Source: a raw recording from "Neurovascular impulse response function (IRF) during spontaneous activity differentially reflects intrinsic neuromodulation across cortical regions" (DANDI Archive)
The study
The authors image the dorsal cortex of awake, head-fixed mice through cranial windows during spontaneous activity, together with pupil size, whisking and body movement as measures of arousal.

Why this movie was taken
It is one of many resting-state recordings, not chosen for what it shows, and may be uneventful. Female Thy1-jRGECO1a mouse with EEG electrodes; no stimulus. Both hemispheres, anterior up (the picture may be rotated or mirrored). Left: population neuronal calcium (jRGECO1a). Middle: norepinephrine (GRAB-NE sensor). Right: total haemoglobin, i.e. blood volume from reflectance. Grey values are change from each pixel's clip median: brighter is more, darker is less; black outside the exposed cortex. 0 to 54 s, 181 frames, about 0.3 s apart; the middle and right panels have a measured frame every 0.6 s with one interpolated between. Smoothed; single cells are not resolved; vessel artefacts can remain; motion and bleaching were not corrected for the clip. No spatial scale. Behaviour log: body movement raised at about 0-6 s and 50-54 s, mostly low between; pupil about 58-60% of eye diameter in the first 6 s, narrowing to about 30% by 48 s, then 47% at the end.

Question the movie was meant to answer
How do neuronal calcium, norepinephrine and blood volume vary over the cortex at rest, and does the relation between neuronal activity and haemodynamics depend on neuromodulation?

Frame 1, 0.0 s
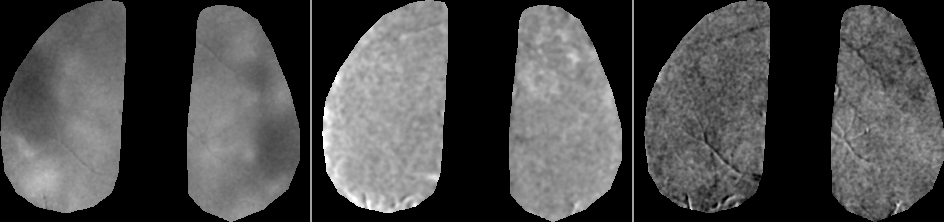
The dorsal cortex of this awake mouse is in an aroused state: the log gives body movement and a wide pupil. Excitatory neurons, mostly pyramidal cells, carry jRGECO1a, so the calcium signal pools their spiking and dendritic input. Locus coeruleus axons release norepinephrine across the cortex, where GRAB-NE reports it outside cells. Pial arteries and penetrating arterioles set blood volume. From other work, active neurons and interneurons dilate arterioles within about a second or two, whereas norepinephrine can constrict them, directly or through astrocytes, so the same neuronal activity may draw different amounts of blood as arousal changes. With no stimulus, the recording tests that relation on spontaneous fluctuations.

At this moment neuronal calcium is uneven but roughly mirrored: lateral cortex, probably somatosensory, is low in both hemispheres, while medial and some posterior areas are higher. Callosal connections and shared thalamic input could produce such symmetry. Norepinephrine is nearly uniform and fairly high, as expected of diffuse release during arousal; the brighter window margins are less trustworthy. Total haemoglobin is low to middling, and in the close-up a branching anterior surface vessel and nearby lateral tissue hold less blood than their clip median. Vasoconstriction could explain this, but paired light-dark vessel edges farther back suggest brain movement, and one frame cannot show a trend.

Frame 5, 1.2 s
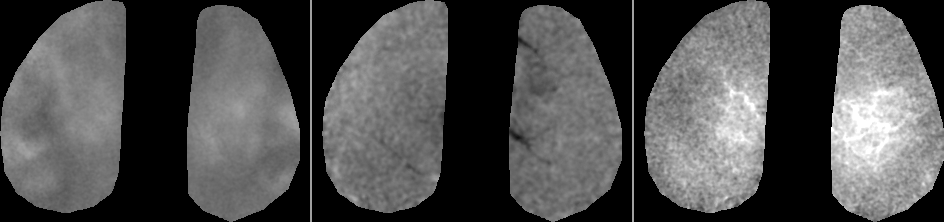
A burst of neuronal activity in medial-central cortex is now drawing blood: functional hyperaemia without a stimulus. Neuronal calcium rises in one hemisphere by 0.3 s and is strong in both by 0.6-0.9 s, then fades by 1.2 s. The site is probably limb sensorimotor cortex, which fits the logged movement. Total haemoglobin climbs over the same territory, faintly along fine surface branches at 0.6 s, then strongly in branches and surrounding tissue at 1.2 s, more in the hemisphere that fired first. The lag of roughly 0.6-0.9 s fits arterioles dilating to signals from active neurons, with the tissue bed filling after them. Lateral cortex stays low in calcium and gains less blood, so the dilation looks regional.

Norepinephrine reads lower almost everywhere by 0.6 s, before most of the blood arrives, so release may have eased. Brain movement could contribute, and the dark vessel edges in the sensor signal are probably movement or vessel residue; because the fluorescence was already corrected for haemoglobin absorption, added blood alone is a weak explanation.

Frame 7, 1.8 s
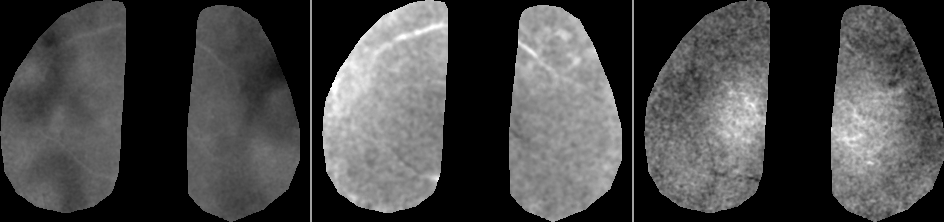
The hyperaemia is now receding as cortical activity falls, but a core of extra blood remains over the medial area that fired. Neuronal calcium drops across both hemispheres, deepest in mirrored anterolateral patches and reached through brief lateral flashes at 1.5 s, so local networks are probably falling quiet together. Total haemoglobin drops below its clip median in lateral and anterior cortex; medially, surface branches fade into a more diffuse tissue signal, as expected if arterioles recoil while capillaries and venules drain more slowly.

GRAB-NE rises over both hemispheres by about 1.5% within 0.6 s, most anterolaterally, where blood is lowest. Renewed locus coeruleus release, as the logged movement would predict, could constrict arterioles there and sharpen the contrast with the active core. Lost neuronal dilating drive could lower the same blood. The bright anterior vessels, faintly matched in the calcium signal, look optical or movement-related, but the spread of the rise across tissue does not.

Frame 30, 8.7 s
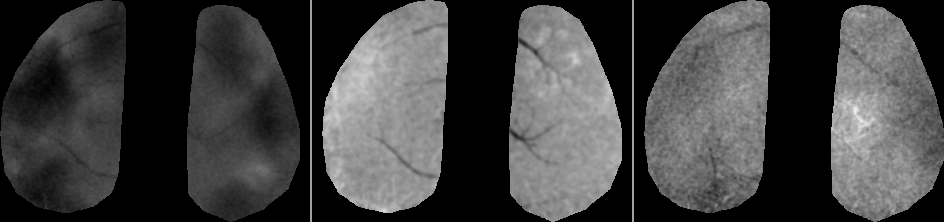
Movement is accompanied by two norepinephrine pulses, and blood drains during each, with a burst of neuronal activity and its hyperaemia in between. GRAB-NE first peaks near 2.4-3.0 s while total haemoglobin falls to a trough on both sides. As GRAB-NE eases toward 4.8 s, medial neurons fire from 3.9 s and blood fills medial cortex at 4.8 s, nearly as strongly as in the first burst, while anterolateral cortex gains none. So neurons can still recruit blood here.

Neuronal calcium then peaks more broadly at 5.4 s, yet blood falls at that moment and sinks to a second trough at 6.6-7.2 s, deepest anteriorly and laterally, as GRAB-NE climbs to its highest so far. This is the clearest mismatch: strong firing without filling. Norepinephrine constricting arterioles fits, although a post-hyperaemic undershoot could contribute. By 8.7 s calcium is deeply low anterolaterally, movement is over, GRAB-NE is easing and medial branches of one hemisphere refill. One-sided anterior rings brighten and fade with the whole sensor field, so they probably mark uneven sensor expression rather than local release.

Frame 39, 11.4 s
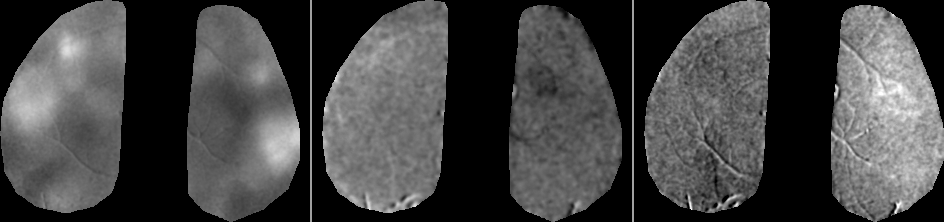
As norepinephrine falls after the movement, cortical networks leave their shared quiet phase and fire in fast, shifting patches. Neuronal calcium appears at roughly corresponding lateral sites at 9.0 s, probably whisker or other somatosensory cortex, and spreads along both lateral margins by 9.6 s. The hemispheres then diverge at 10.2 s, when one anterolateral area falls silent while the opposite lateral cortex peaks. A medial patch at 10.5 s gives way to a narrow oblique band at 10.8 s, perhaps activity along an areal border, and strong mirrored anterolateral foci at 11.1 s precede lateral patches at 11.4 s. Recurrent and callosal excitation could drive this.

GRAB-NE declines steadily in both hemispheres, even where blood does not rise, so lower release and clearance probably explain most of it. In the other hemisphere, the medial blood core fades by 10.2 s, then filling becomes broad by 11.4 s, following the strongest lateral firing but extending well beyond it. Weaker constriction could help, yet its one-sidedness argues against norepinephrine alone, and paired vessel edges show movement.

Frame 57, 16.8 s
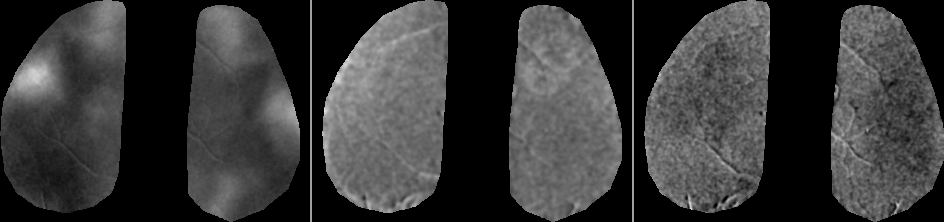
Bilateral lateral firing is again followed by clear functional hyperaemia, now in a calmer mouse with GRAB-NE mostly low. Neuronal calcium sharpens into roughly mirrored patches at 12.3 s and merges into large lateral fields at 13.2 s. Lateral cortex fires again at 14.1-14.4 s, strongest in one hemisphere at 14.4 s, before shrinking to near quiet by 15.9 s. Blood gathers over one lateral field at 13.2 s. In the other hemisphere a branching vessel bed medial to the firing fills at 14.1 s and much of the surrounding cortex by 15.0 s, about 1-2 s after the 13.2 s field, with the second burst probably adding to it. Its offset suggests that dilation follows the arterial supply as well as the active tissue.

GRAB-NE steps up on both sides at 16.2 s, as logged whisking rises, and blood reaches its low only at 16.8 s. That order fits a brief norepinephrine pulse promoting constriction, though reduced dilating drive could suffice. GRAB-NE also darkens over blood-filled tissue; the signal was corrected for haemoglobin, and in another mouse a sensor unable to bind norepinephrine brightens slightly with blood, so absorption is a poor general explanation.

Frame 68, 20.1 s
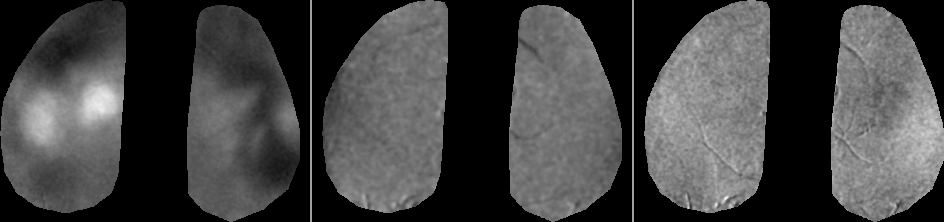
Cortical networks are alternating between local firing and silence, and the lateral bursts again draw blood. The anterolateral area that fired at 16.8 s is quiet by 17.4 s and deeply low by 18.0 s, as is lateral cortex opposite, probably through adaptation currents, inhibition and lost recurrent drive. Both lateral margins fire at 18.6 s and more broadly at 19.5 s. At 19.8 s nearly all cortex except posterior areas falls silent in both hemispheres at once, and 0.3 s later one hemisphere bursts in separate lateral and medial patches while the other's posterolateral cortex is still low. So wide a silence followed at once by firing resembles the down and up phases of a slow wave; at one measurement per 0.3 s the order across areas cannot be followed.

Blood bottoms out laterally at 17.4 s, recovers, then fills most strongly in the margin that fired at 18.6-19.5 s, about 1 s later, while cortex just medial stays low. This fits regional functional hyperaemia.

GRAB-NE falls until about 18.6 s, consistent with less release, then steps up at 19.2 s while blood is unchanged, so a small pulse of release is possible and did not prevent the local filling.

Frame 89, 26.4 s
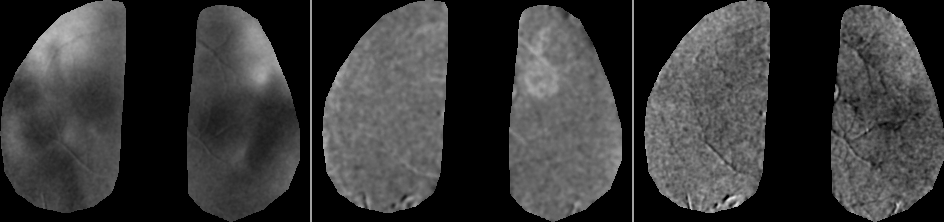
Focal firing draws focal blood, then vessels drain broadly while neurons keep firing. One hemisphere's medial calcium patch fades by 21.0 s as blood concentrates over the same place and lingers at 22.2 s. Its lateral partner, active at the same time, gains no comparable core, so equal-looking firing need not buy equal dilation; arterial supply or interneuron recruitment may differ.

Neurons next fire at mirrored anterolateral foci, seen at 21.0 and 23.4 s, while neighbouring cortex goes deeply quiet. This is probably motor or whisker-related cortex linked through the callosum. Blood follows there by 23.4 s, much more strongly on one side.

Anterior fields fire again at 25.2 s, lateral cortex bursts in one hemisphere at 25.8 s and the other at 26.1 s, and the anterior fields return by 26.4 s. Total haemoglobin has meanwhile fallen widely since 25.8 s, most in one hemisphere, where branching vessels darken; only its anterolateral margin retains somewhat more blood. GRAB-NE steps up on both sides at 25.8 s, alongside a small logged rise in movement, so a pulse of norepinephrine may be constricting vessels broadly, though filling after these bursts may simply not have arrived.

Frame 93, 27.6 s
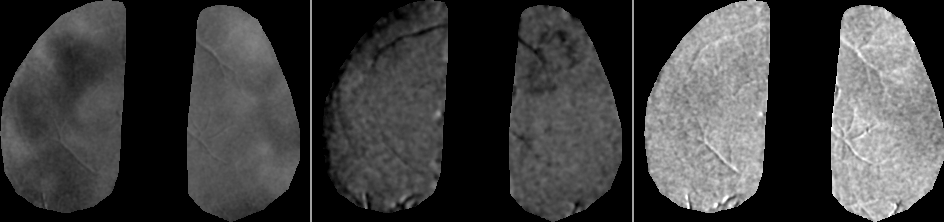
Blood returns first to the anterolateral cortex that fired, then surges across both hemispheres, so local hyperaemia merges into a shared vascular swing. Total haemoglobin recovers along both anterolateral margins by 27.0 s, nearly 2 s after those neurons began firing.

By 27.6 s the drained branching vessels are full, with tissue around them. Filling includes lateral cortex, whose neurons burst at 25.8-26.1 s and then fell deeply silent at 26.7 s, so a lag of about 1.5 s could account for that part. Medial and posterior neurons fire modestly only at 27.0 s, perhaps too late to explain filling there. Arterioles relaxing together, or a systemic pressure change, probably adds a global component.

GRAB-NE falls on both sides as blood rises, consistent with weaker norepinephrine constriction. The one-sided ring dims with the rest of the sensor field, as a patch of uneven expression would; dark anterior vessels may be residual absorption or movement.

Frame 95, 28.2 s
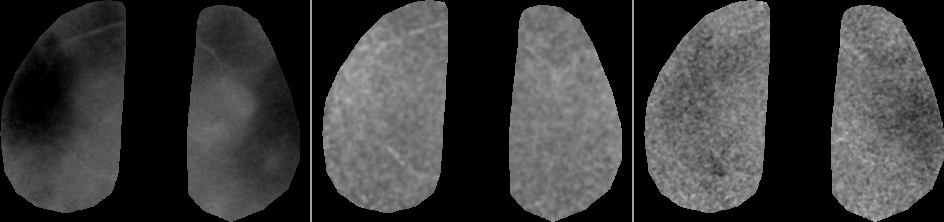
Lateral cortical networks in both hemispheres fall quiet together while medial and posterior neurons stay relatively active. One anterolateral margin flashes at 27.9 s, then collapses within 0.3 s as neuronal calcium sinks deeply in the opposite anterolateral cortex and along the flashing side's lateral margin. Lost recurrent and callosal excitation could spread this silence. Less blood should brighten the sensor, so absorption does not explain the dip. The spared medial area, sharply bounded in one hemisphere, is probably limb sensorimotor cortex.

Total haemoglobin drops on both sides by 28.2 s, most laterally, and surface vessels lose contrast. Given the usual lag, the lateral lows probably follow the silence at 26.7 s more than the present one.

GRAB-NE rises almost uniformly by 1.5-1.9% within 0.6 s. Diffuse norepinephrine release fits such uniformity and the slightly raised movement in the log, and could help constrict arterioles; vessels reversing from dark to bright are better read as movement or residual vessel signal. The blood surge lasted only one measured frame, so a brief pressure pulse or movement may have added to it.

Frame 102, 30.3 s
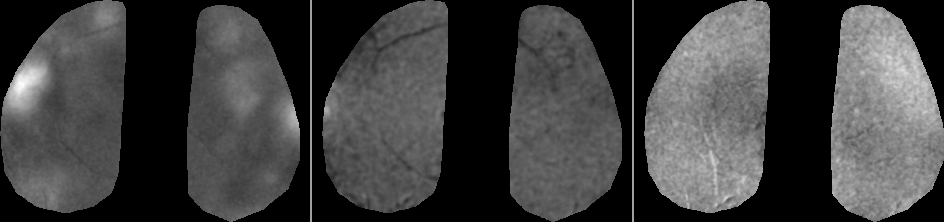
The cortical blood supply goes through another full drain-and-refill, with local neuronal firing probably shaping where it refills. Total haemoglobin falls on both sides to a trough at 28.8-29.4 s, deepest laterally in one hemisphere, soon after the lateral silence at 28.2 s. Mirrored anterolateral neurons flash at 28.5 s, lateral cortex fires at 29.1 s, more strongly in the more drained hemisphere, and scattered lateral patches follow at 29.4 s. By 30.0-30.3 s blood has returned widely, most strongly in anterolateral cortex of the more drained hemisphere, while a medial area opposite stays low. That lag fits hyperaemia; the compact, mirrored lateral bursts at 30.3 s are too recent to have caused it.

With blood peaks near 27.6 and 30.3 s, the swing may be shared vascular tone, although sparse sampling could alias breathing.

GRAB-NE peaks at 28.8-29.4 s, during the trough, and falls on refilling, as norepinephrine constriction would predict. Anterior vessels reverse from bright to dark with it, probably movement or imperfect correction at vessels, but the rise also spans tissue between them.

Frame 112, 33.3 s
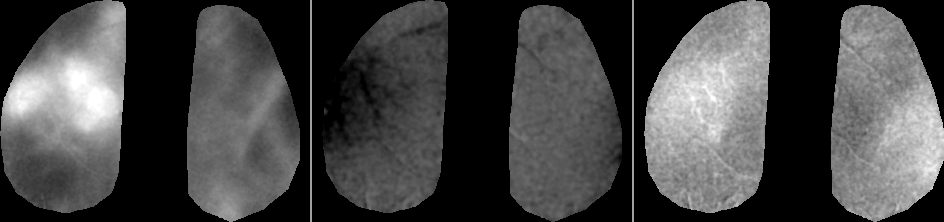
Sustained lateral firing now draws regional hyperaemia in both hemispheres, and blood outlasts the activity that recruited it. The compact bursts at 30.3-30.9 s break up by 31.2 s with little local filling afterwards. At 31.8 s neurons fire again in mirrored lateral cortex while anterolateral areas fall deeply silent, and the lateral activity strengthens to 32.7 s. One hemisphere then recruits a large medial field, probably through corticocortical links to sensorimotor cortex, whereas its partner drops to a narrow oblique band.

Blood is low to middling at 31.8 s, begins to recover by 32.4-32.7 s, and by 33.3 s fills branching surface vessels and tissue in the still-active hemisphere, and posterolateral cortex opposite, where neurons are already quiet. This 1 s lag fits dilation following recent rather than present firing; longer bursts probably recruit it better.

GRAB-NE darkens sharply, but mainly laterally in the active hemisphere, in a branching pattern. Diffuse locus coeruleus release would hardly fall so locally. Blood volume alone is not the answer either: opposite lateral cortex gains as much blood with about half the darkening. Changing oxygenation in draining veins, imperfectly corrected, or a local fall in norepinephrine remain possible.

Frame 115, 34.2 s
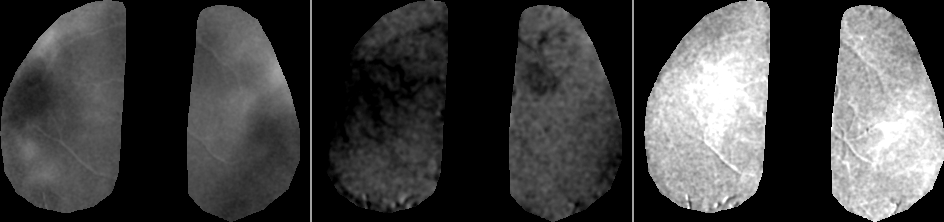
Blood keeps rising after the neurons that probably recruited it have gone quiet, so hyperaemia is trailing its trigger. The lateral and medial bursts collapse between 33.3 and 33.9 s, too abruptly for a slow vascular change, and probably through inhibition and lost recurrent excitation. By 34.2 s, mirrored lateral fields are deeply silent while both anterolateral margins recover slightly.

Total haemoglobin brightens along fine surface branches and, by 34.2 s, throughout the tissue between and beneath the earlier active patches. Dilating arteries feeding a filling microvascular bed would give this, although the core is now at the top of the display range, so branches and tissue can no longer be separated. Opposite, posterolateral blood also concentrates about 1.5 s after firing there, despite present silence.

GRAB-NE darkening spreads medially along branching vessels in the more blood-filled hemisphere, but along different branches from those filling brightest. The other hemisphere darkens in an anteromedial patch, away from its blood core. Total blood volume therefore cannot explain the signal; oxygenation or vessel depth may contribute, and so may some fall in norepinephrine, because the darkening is present on both sides. Neither local pattern alone is good evidence for diffuse change.

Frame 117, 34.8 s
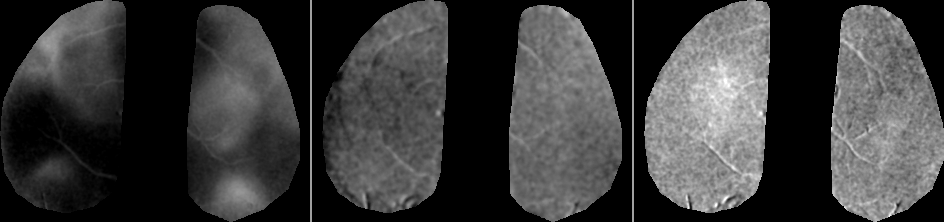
The hyperaemia now collapses as the dilating drive lapses, while neuronal firing reorganises differently in the two hemispheres. In the more blood-filled one, silence spreads from lateral cortex to the midline by 34.8 s, sparing a small posterior patch and a recovering anterior field. Opposite, neurons fire in a central-medial patch, probably sensorimotor or parietal, and a posterior patch, probably visual. Such asymmetry argues for local recurrent or thalamic drive rather than callosal synchrony.

Total haemoglobin falls across both hemispheres, almost erasing the posterolateral core and leaving a weak central remnant where activity had been strong. Recoiling arterioles fit, although so wide a fall within 0.6 s also suggests shared vascular tone or pressure. The new firing is too recent to have recruited blood.

GRAB-NE recovers on both sides, by about 1.5%, as its dark branching vessels disappear. The vessel pattern probably reflects imperfect correction as the veins' oxygenation changes, while the field-wide part could be renewed norepinephrine release opposing the dilation; one step cannot separate them.

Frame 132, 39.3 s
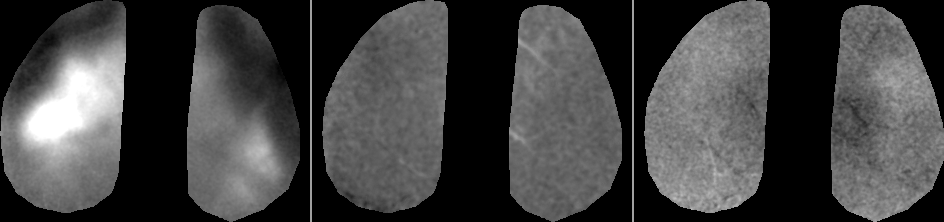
Cortical neurons pass through a mostly quiet spell broken by brief firing and then produce a powerful, largely one-sided burst. After an even recovery at 35.4 s, neuronal calcium sinks to deep silence across most of both hemispheres at 36.3 s, fires laterally at 36.6-36.9 s, and falls low again by 37.2-37.8 s. Lateral foci at 38.4 s and posterior firing at 38.7 s fade by 39.0 s. The large oblique field reaching medial cortex then erupts within 0.3 s, rather than growing steadily, probably through recurrent excitation across somatosensory and sensorimotor areas. Anterolateral cortex is silent on both sides, while the opposite hemisphere fires only modestly, posterolaterally.

Total haemoglobin falls further at 35.4-36.3 s, notably in the opposite central-medial area that fired at 34.8 s, so that firing drew no clear local hyperaemia. Blood recovers broadly by 37.8 s, then medial lows emerge; the burst is too recent to have filled its vessels.

GRAB-NE dips at 38.4 s without blood rising, so absorption explains this poorly. Lower norepinephrine would fit the narrowing pupil, and a drowsier cortex might favour large synchronous bursts, but the dip is small.

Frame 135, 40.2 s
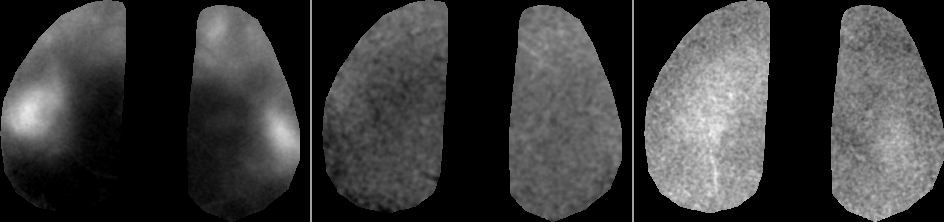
The large one-sided burst is now drawing a matching one-sided hyperaemia, the clearest coupling for some time. Neuronal calcium in the burst field collapses within 0.3 s to small remnants. Total haemoglobin then rises between 39.6 and 40.2 s across that hemisphere, most over the former burst and along a vessel behind it, about 0.9 s after the peak. Opposite, where firing was modest, blood gains only a faint posterolateral core, so dilation seems graded to recent activity.

By 40.2 s neurons fire in mirrored lateral cortex, probably whisker somatosensory, while medial and posterior cortex falls deeply silent on both sides. Silence where neurons had barely burst suggests network-wide inhibition or lost drive, not just local fatigue; blood rises little there, so absorption is an unlikely cause.

GRAB-NE darkens mainly beneath the blood-filled tissue. So local a change is unlike diffuse release and may be imperfect correction in filling vessels, but slight anterior dimming at 39.6 s precedes the filling, so a modest fall in norepinephrine is not excluded.

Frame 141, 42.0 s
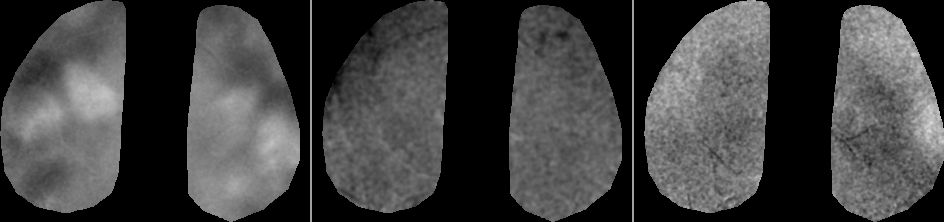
Blood supply is now dividing between draining medial cortex and perfused lateral cortex, roughly following firing about a second earlier. The mirrored lateral bursts shift to both anterolateral margins by 40.5 s, break into patches, then peak as compact lateral foci at 41.1 s. They largely collapse by 41.4 s, when mirrored central-medial fields, probably sensorimotor, begin to take over, strengthening to 42.0 s as lateral patches join. This relay suggests activity passing between linked areas and across the callosum, although each step is only one measurement.

Total haemoglobin falls medially, most in the hemisphere that missed the large burst, where branching vessels darken by 41.4 s. That lag from the deep medial silence at 40.2-40.5 s fits lost dilating drive. Its lateral margin fills by 41.4-42.0 s after the local burst, while medial firing is too recent to have recruited blood.

GRAB-NE rises medially on both sides at 41.4 s, by about 1% even in the opposite hemisphere, where medial blood is already low and does not change, so absorption cannot explain it; a small release is possible. It slips back by 42.0 s, most anteriorly, which does not establish falling norepinephrine.

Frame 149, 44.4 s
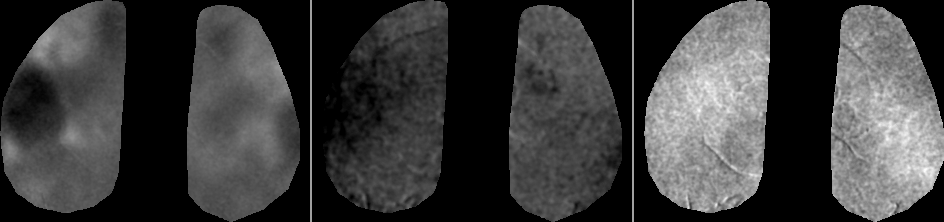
Bilateral lateral networks fire a strong synchronous burst and then fall silent at the same site, while blood arrives behind it. The medial activity largely fades by 42.3 s. Mirrored anterior foci fire at 42.9 s, then compact lateral fields, probably whisker somatosensory cortex, peak at 43.5 s, larger in one hemisphere. At 43.8 s firing passes to central and medial cortex on both sides, broadest in the other hemisphere. By 44.4 s the larger lateral burst site is deeply low with a sharp border while anterolateral neurons recover, so local adaptation currents and inhibition fit better than network-wide silence. The narrowing pupil suggests falling arousal, which may favour such on-off swings.

Medial blood refills by 42.3-42.9 s, as expected after the firing at 41.7-42.0 s, although filling elsewhere implies shared vascular tone. By 44.4 s blood concentrates in the larger burst's hemisphere and in posterolateral cortex opposite, about 0.6-0.9 s after firing in each.

GRAB-NE recovers its anterior dimming by 42.9 s, then darkens on both sides, most near the larger burst as blood fills. Lower norepinephrine fits the bilateral part; the local excess may be imperfect correction in filling vessels.

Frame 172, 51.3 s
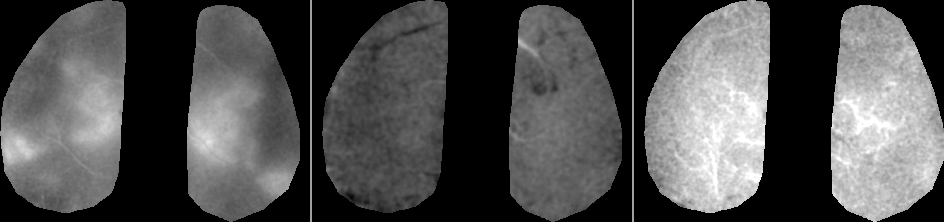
The mouse is rousing: sensorimotor cortex switches on in both hemispheres as the logged movement resumes, and its arteries fill behind it. Before this, during the narrow-pupil period, anterior neurons are active at 45.6 s while lateral and posterior cortex stays quiet. Blood remains anterior at 46.8 s and drains posteriorly, as recent activity would predict. A one-sided lateral burst at 48.0 s becomes bilateral at 48.6 s and gives way to anterolateral foci at 48.9 s. At 49.5 s compact mirrored lateral fields, probably whisker somatosensory, fire strongly amid silence elsewhere.

Posterior neurons join at 49.8 s, and by 50.1 s cells fire across medial and posterior cortex while anterolateral areas are quiet, although medial blood is still low. At 51.3 s the firing has sharpened into mirrored medial fields and posterolateral foci, and total haemoglobin rises broadly, most along medial branching vessels, probably dilating pial arteries. This roughly 1 s lag echoes the opening movement's hyperaemia.

GRAB-NE, at its lowest for much of this period, is modestly higher at 49.8-50.1 s, then dims little despite the large filling. Any early norepinephrine release clearly does not prevent dilation here; the anterior vessel contrast is probably movement.

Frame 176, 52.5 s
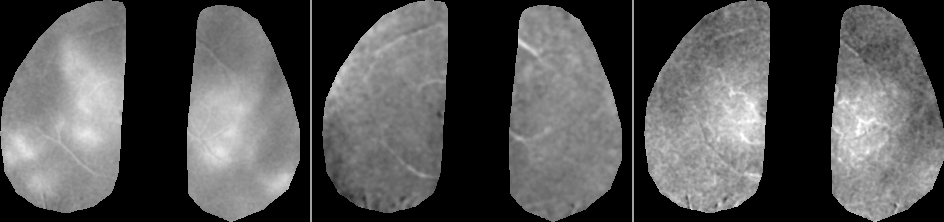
Movement-related sensorimotor activity is now holding its blood supply while the surrounding cortex drains, so a broad filling narrows to a medial hyperaemic core. Neurons in the mirrored medial fields keep firing, with only a slight dip at 51.6 s. This is steadier than many earlier bursts, which collapsed within 0.3 s, and sustained motor and sensory drive probably supports it. Total haemoglobin peaks at 51.6 s along medial branches and nearby tissue; by 52.2 s anterior and lateral cortex fall sharply, while the core persists with narrower bright branches. The posterolateral foci also keep firing but gain no comparable core, so dilation is not set by local activity alone.

GRAB-NE rises across both hemispheres by 52.2 s, including over the still blood-filled core. Lower absorption explains that poorly, so renewed release as the mouse rouses is plausible; norepinephrine could constrict arterioles outside the core, sharpening the contrast much as at 1.8 s. The vessels brightening in both fluorescence signals, however, point to absorption or movement.

